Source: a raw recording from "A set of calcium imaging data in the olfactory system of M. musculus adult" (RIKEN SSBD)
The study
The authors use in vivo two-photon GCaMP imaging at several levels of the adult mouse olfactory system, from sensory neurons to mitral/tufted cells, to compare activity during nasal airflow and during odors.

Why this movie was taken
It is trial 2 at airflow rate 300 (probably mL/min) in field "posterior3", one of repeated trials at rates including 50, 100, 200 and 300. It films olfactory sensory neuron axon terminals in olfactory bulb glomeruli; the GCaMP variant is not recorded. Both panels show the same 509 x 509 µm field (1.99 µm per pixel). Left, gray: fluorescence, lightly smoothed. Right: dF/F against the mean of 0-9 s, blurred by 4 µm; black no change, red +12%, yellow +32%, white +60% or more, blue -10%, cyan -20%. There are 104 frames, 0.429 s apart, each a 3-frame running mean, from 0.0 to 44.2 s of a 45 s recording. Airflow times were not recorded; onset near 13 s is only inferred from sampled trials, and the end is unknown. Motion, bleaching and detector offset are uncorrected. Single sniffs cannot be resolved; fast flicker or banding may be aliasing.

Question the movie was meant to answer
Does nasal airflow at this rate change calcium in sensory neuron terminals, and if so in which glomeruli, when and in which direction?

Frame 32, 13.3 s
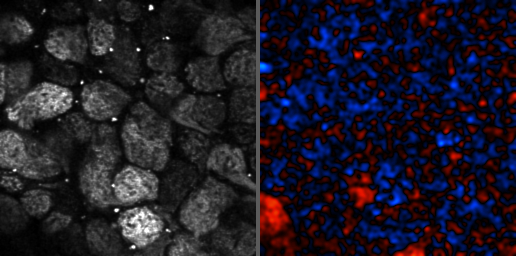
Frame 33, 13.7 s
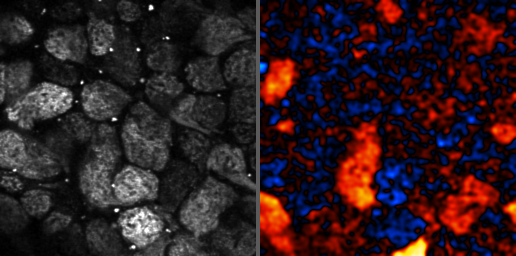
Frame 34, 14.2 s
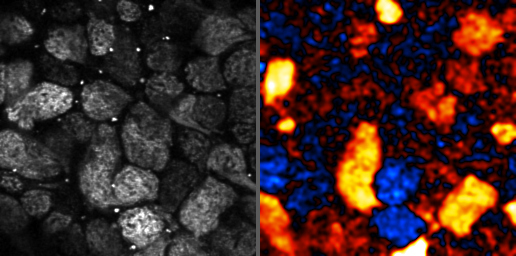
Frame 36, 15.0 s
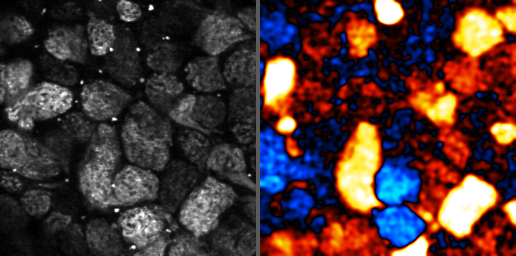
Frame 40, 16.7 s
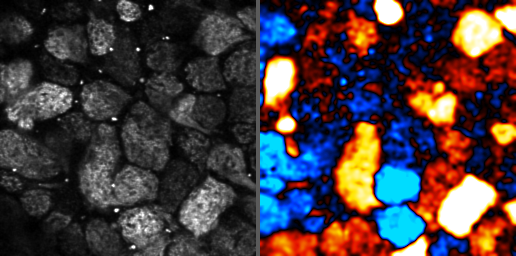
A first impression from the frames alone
One of the first glomeruli to respond reverses from excitation to suppression within about 2 s. Seen: it rises about 10% at 13.3 s and 20% by 14.2 s, is at baseline by 15.0 s, 15% low by 16.7 s and about 20% low by 22.3 s, while other responders stay raised. It starts recovering only after about 30 s, later than the bright pair. Inference: a brief drive and a slower loss of tonic input may be superimposed. The companion trials at 100 and 50 reportedly stayed raised, so the reversal may depend on flow.

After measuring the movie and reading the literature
Strong airflow briefly excites, then suppresses one glomerulus
In one spot of one mouse's olfactory bulb, nerve endings from the nose lit up for one to two seconds when strong airflow started and then fell far below their resting level for more than ten seconds in all four strong-flow recordings examined, but not in the two weaker-flow ones.

The mechanism cannot be tested here: there are no spikes, drugs, epithelial recordings, filtered-air controls or valve times. What can be tested is the signal.

Most responding glomeruli in this field brighten or dim when airflow begins and keep that sign. One dim glomerulus in the lower-left corner does both. In the main movie it rises 10% by 13.3 s and 21% by 14.2 s, is at baseline by 15.0 s and 16% below by 16.7 s. The display stops at -20%; with the dark gap subtracted, the signal falls 70-75% below rest. The minimum is at 24.5 s and half-recovery at 38.6 s, against 29.2 s for the bright pair. Recovery is slow rather than postponed to 30 s.

It is not an artefact of handling. The reversal fills the glomerulus, the texture persists, drift is under half a pixel, and the surround is flat, weakly suppressed or opposite. Another baseline window gives the same plateau, and a three-frame mean cannot create a ten-second dip.

The reversal appears in 4 of 4 trials at 200-300 and 0 of 2 at 50-100. At 100 a 33% peak settles near +6%; at 50 the rise persists at +29%. A 100 and a 300 trial with matched resting signal go opposite ways. The 50 trial has no matched baseline, and 50, 100 and 200 are single trials. Automatic segmentation found one reversing segment among 39 in three of the four reversing movies; in 300_1 only the hand-drawn region shows it.

The first reader's loss of tonic input is supported in part, since resting signal is lost and other glomeruli are suppressed without any rise. A single process could also explain it. With increasing odour, a mouse glomerulus goes from sustained to transient and below baseline; GABA-B and D2 blockers leave this intact and a model attributes it to depolarisation block. I put block here at about 50%, as inference.

Some measurements oppose it. There is no rebound at 300 and little at 200; at 100 the signal first dips when other responses end; and the smaller percentage peak at high flow is partly a baseline effect, with absolute peaks within about 20% of one another. Presynaptic inhibition and washout remain open. The bottom-edge glomerulus adapts less at high flow, so this is no general rule.

What is left as new is the stimulus: flow rate, with no named odour. Puffs silence receptor neurons lacking OMP, but heterozygotes keep firing, which does not favour a purely mechanical account. Trace odour delivered faster is equally possible. The source paper was not available and may plot this. Randomised filtered-air flow, imaging cell bodies in the nose with and without blockers, would decide.

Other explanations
(1) Presynaptic GABA-B/dopamine inhibition, about 18%. For: more glomeruli respond at high flow (up-only segments 16-18 of 39 at 200-300, 8 at 100, 3 at 50). Against: the similarly early bottom-edge glomerulus stays at >=60% at 300; the dip outlasts the other responses by >10 s; blockers left the odour-driven adaptation intact. Not tested here.
(2) First reader's version, brief drive plus loss of tonic input (washed-out background odour or lost breathing drive), about 18%. For: 5-9 of 39 segments are suppressed with no clear rise at each rate, so tonic input is lost elsewhere. Against: needs two processes and does not by itself predict sustained excitation at 50.
(3) A second, inhibitory ligand in the air that wins at high flow, about 9%. Receptor antagonism is known; nothing here tests it.
(4) Trial order or slow baseline change making the apparent flow dependence, about 4%. The matched 100_3/300_2 pair argues against it; order is unknown.
(5) Motion, focus, neuropil, bleaching, averaging or display artefact, about 1%.

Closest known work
PMC11633753 (opened): nearest. Mouse olfactory receptor neuron terminals; the most sensitive glomerulus shifts from sustained at weak odour to rapid adaptation below baseline at strong odour, with smaller peak and delayed rebound; GABA-B/D2 blockers leave it; a model gives depolarisation block. Same: cell type, compartment, intensity-dependent reversal in one glomerulus. Differs: odour concentration at constant flow. Left as new: the variable is flow rate with no named odour.
PMC7198493 (opened): mechanical puffs silence OMP-knockout receptor neurons; heterozygotes burst and adapt but keep firing. Same: mechanical stimulus, silencing by depolarisation. Differs: knockout, electrophysiology, no glomerular flow series. The heterozygote result counts against simple mechanical silencing in normal mice.
PMC13116878 (opened): resting glomerular activity depends partly on nasal airflow; no reversal in passages read.
PMC3027679 (opened): flow rate reshapes rat mitral/tufted activity, including with deodorised air; output cells.
PMC7335155 (opened): receptor antagonism in mouse sensory neurons.
PMC4585128 (opened): habituation after 30 s odour reflects reduced peripheral input.
Iwata 2017 and Inagaki 2020: not opened; seen only as citations.

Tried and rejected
Drift, focus change, neuropil, clipping, choice of baseline window and running mean as causes. Unequal resting brightness as the cause of the sign: rejected for the 100_3/300_2 pair only; 50_2 is unmatched. Other reversing glomeruli: automatic segmentation (39 usable segments, approximate, some merged or split) finds one reversing segment in 300_2, 300_3 and 200_3, which is the corner glomerulus merged with its neighbour, and none in 100_3 or 50_2; it misses the reversal in 300_1, where the merged segment hides the smaller peak, although the hand-drawn region shows it. A laxer cut (>2% rise) adds one border segment beside the bright pair, likely edge mixing. Small patches, including part of the oval, show 2-4% rises before suppression, so weaker examples are not excluded. Field-wide faster adaptation at high flow: rejected, as the bottom-edge glomerulus is transient at 50-100 and sustained at 300. 'Peak shrinks with flow' was weakened to baseline-dependent. Ten searches did not retrieve the source.

